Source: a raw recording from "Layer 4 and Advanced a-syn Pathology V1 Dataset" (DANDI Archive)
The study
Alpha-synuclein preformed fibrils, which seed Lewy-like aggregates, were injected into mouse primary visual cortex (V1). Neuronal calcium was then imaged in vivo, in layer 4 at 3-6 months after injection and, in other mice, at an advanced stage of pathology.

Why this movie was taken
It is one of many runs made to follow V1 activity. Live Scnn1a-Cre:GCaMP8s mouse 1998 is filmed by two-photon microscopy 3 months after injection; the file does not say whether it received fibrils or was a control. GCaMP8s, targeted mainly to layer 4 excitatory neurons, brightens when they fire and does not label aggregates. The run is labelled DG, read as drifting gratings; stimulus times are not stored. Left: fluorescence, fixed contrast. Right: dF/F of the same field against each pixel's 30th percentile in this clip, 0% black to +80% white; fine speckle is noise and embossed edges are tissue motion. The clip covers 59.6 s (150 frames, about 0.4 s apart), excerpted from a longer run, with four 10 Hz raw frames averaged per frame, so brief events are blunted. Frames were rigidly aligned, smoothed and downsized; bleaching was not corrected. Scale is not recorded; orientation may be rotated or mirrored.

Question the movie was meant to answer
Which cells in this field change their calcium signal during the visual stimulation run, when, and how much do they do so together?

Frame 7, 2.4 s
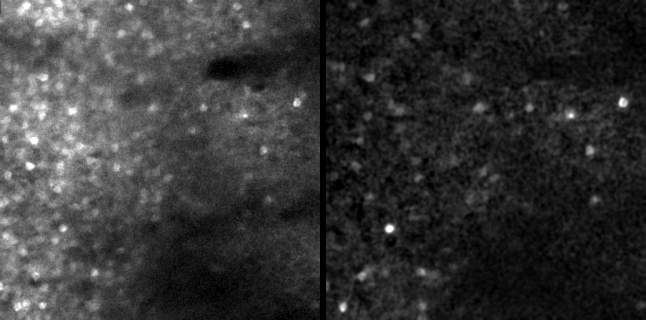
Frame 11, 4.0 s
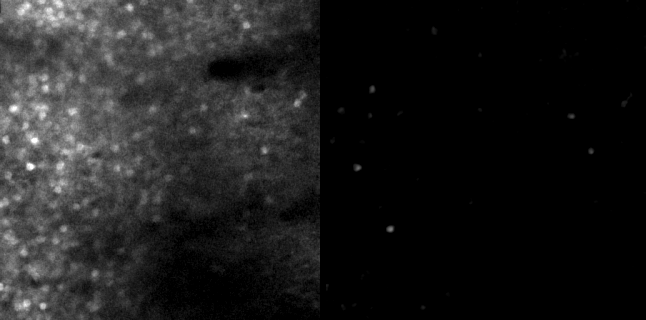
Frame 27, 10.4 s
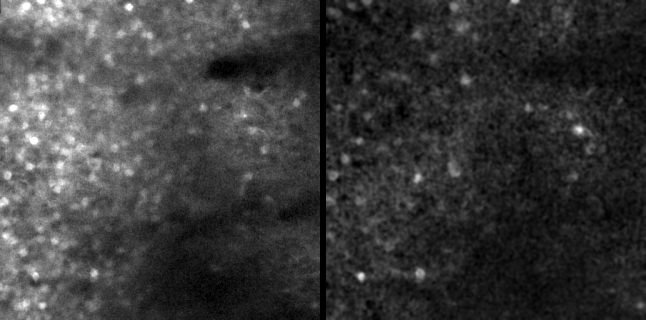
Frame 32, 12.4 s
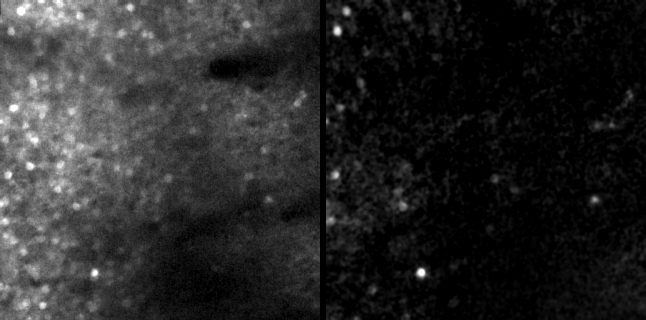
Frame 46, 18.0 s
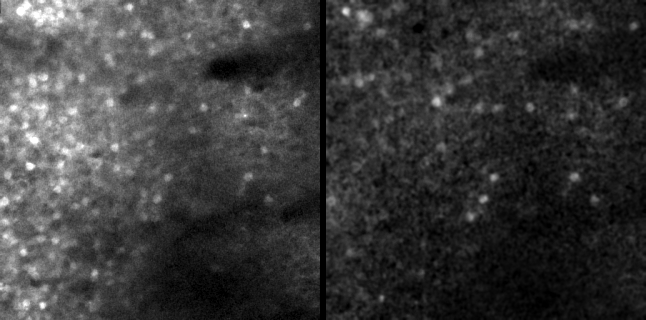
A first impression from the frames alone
Several neurons return about 32 s after an earlier response, close to eight of the 4 s cycles. The notes mostly treat these bouts as new groups, but matching positions across the sheets suggests the same cells return. The early-plateau neuron (1.6-4.8 s) has a soma at the same place at 34.0 s. The inner soma that is strong at 18.0-18.8 s lies where the ceiling-level soma appears at 50.0-50.8 s. The upper-edge neuron is raised at 26.4 s and flares again at 58.4 s, and another cell at that edge is raised near 26-30 s and again near 56-59 s. A fixed sequence of eight grating conditions, each about 4 s, would bring tuned cells back after about 32 s, so the movie may carry a readable stimulus order even though no stimulus times are stored. This is post hoc and by eye. There are counterexamples: the strong core of 21-27 s is not clearly back at 53-59 s, the sparse-side pair is not clearly back 32 s later, and the upper-edge neuron is strongest at 34.0 s, off this schedule.

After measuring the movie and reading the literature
A few neurons recur, but no 32-second cycle
Four of 65 repeatedly active visual-cortex neurons brighten again about 31-33 seconds after an earlier response, but that is no more than chance gives, so this one-minute clip does not reveal a repeating order of eight visual patterns.

Limits first: there is no stimulus log, and only 60 s of a 150 s run was supplied, so the decisive tests cannot be run. The tests that can be run do not support a 32 s cycle.

The reader proposed that neurons in this V1 field answer again after about 32 s, as they would if eight gratings, each about 4 s, came in a fixed order. The sightings are largely right. The early cell at 2.0 s and the spot at 33-34 s are one soma, as are the inner cell at 18.4 and 50.8 s. The upper-edge neuron does return at 58.8 s, but its first bout lasts about 10 s, so lags of 24 to 32 s all fit. Its edge neighbour is raised broadly, without discrete responses. The field also rises and falls about every 4 s, here and in a second run of this mouse, which suggests but does not prove a paced stimulus.

The generalisation fails. Four of 65 cells with more than one response have a pair near 32 s; shuffling responses among cells gives 4.1, with four also at 28 and 36 s and nine at 24 s. Counting pairs gives 4 against 5.7. Had 8% or more of responses been followed by a detectable return, the test would nearly always have seen it; for strong responses alone the corresponding figure is 15%. Population similarity shows no 32 s peak, though one version is weak.

None of five other movies shows a robust excess, while the same count finds a 24 s recurrence in rec_16239365. Evidence against my reading: merging bouts produced a pooled 32 s excess (64 against 48.6, p 0.018; strong responses p 0.008). That null allowed short gaps that merging had removed from the data; with gaps matched, it is 64 against 60.1, p 0.31, and 45 against 38.6, p 0.17 for strong responses. The early frame also partly recurs with its own cell masked (98th percentile), leaving room for a similar stimulus.

What is enriched in this movie is another response one cycle later (22 pairs against 11.3). Whether similar successive gratings, state or calcium dynamics cause this is untested.

The best account is selection: with dozens of cells active more than once, a few return near any chosen lag. Averaging and alignment cannot create the single-cell returns, but the short excerpt makes chance matches easy to overread. The nearest paper opened, PMC8397766, uses a fixed 12-direction sequence; PMC6971207 uses pseudorandom eight-direction blocks. Both designs are ordinary, and nothing new remains. Orders longer than about 45 s, or returns in under about 8% of responses, are not excluded.

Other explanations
1. Fixed order of eight conditions, one per 4 s cycle (about 4%). For: 4 s field rhythm; the inner cell; the early frame's partial recurrence. Against: no excess at 32 s with adequate power for a return rate of 8% or more in the main movie. Not excluded below that rate.
2. Randomised order in which a similar grating happened to recur. This does not compete with "no 32 s regularity"; it is one possible cause of single returns. For: pseudorandom blocks are used in comparable work (PMC6971207). Against/untestable: no log, and split-half similarity of cycles in the main movie is indistinguishable from its null (0.32 vs 0.27 +/- 0.13), so conditions cannot be read.
3. Fixed order of another period (about 6%). 24 s: main 12 vs 6.9, p 0.037, but p 0.03-0.44 across settings and 0.05 with matched null; strong responses in 16239381 9 vs 4.1, p 0.007; 16239365 p < 0.001; but pooled without 16239365 62 vs 64.1, p 0.63. Post hoc. The 16239365 case is two broad multi-cell bouts (about 12-19 and 36-43 s), equally compatible with state. Periods beyond about 45 s cannot be tested in the clip.
4. Motion, focus or a neighbouring cell (under 3% for early and inner cells): same soma at both times and those times are not the ten lowest-correlation frames.
5. Locomotion or arousal bouts: possible, untested, no behavioural record.

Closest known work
Nearest: PMC8397766 (passages opened): mouse V1 two-photon, 12 grating directions in a fixed order, 2 s each plus 4 s gray, 8 repeats. Same: the principle that a fixed sequence brings tuned cells back. Differs: known order, many repeats, GCaMP6s, no fibrils. Nothing new is left here, because the corresponding periodicity is not found.
PMC6971207 (passages opened): eight directions pseudorandom within blocks, 3 s plus 5 s gray; the study includes Scnn1a layer 4 cells. Differs: random order, so no fixed return lag expected.
PMC7092962 (passages opened): more grating-responsive cells in layer 4 than superficial layer 2/3; does not address return lag.
PMC8643497 (passages opened): striatal fibril seeding, somatosensory layer 2/3 two-photon, raised activity and synchrony; other area, no grating result in the passages read.
PMC6448874 (not opened, abstract only): single-cell tuning to gratings in V1.

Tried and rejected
- Tests that could not be run: alignment to the stimulus log (none stored) and the unused 90 s of the run (only raw frames 490-1089 of 1500 supplied).
- Population-vector correlation with circular shifts: no 32 s peak; null imperfect because cells share bouts, so interval shuffles and cycle permutations were added.
- Cycle-binned similarity: low power, little weight.
- Bout-merged counts with unmatched null: apparent 32 s and 24 s pooled excess. Rejected because merging forbids short gaps in the data but not in the shuffles; the matched null gives p 0.31 and 0.17 at 32 s.
- 44 s rise in main (z 2.8, corrected threshold 3.0): few pairs, rejected.
- 24 s in main: setting-dependent, not established.
- Cross-run cell matching for mouse 1998: registration to 16239381 failed (r 0.06); 16239385 gave r 0.42 at a large unverified offset; not pursued.
- Processing: no duplicate consecutive frames, 0.1% of left-panel pixels saturated. Averaging four frames blunts brief events and could hide weak returns, but cannot place a soma's transient 32 s later. Rigid alignment and the 30th-percentile baseline likewise have no 32 s time scale (inference). The excerpt matters: 60 s leaves only 28 s of start times for a 32 s pair and invites chance matches.

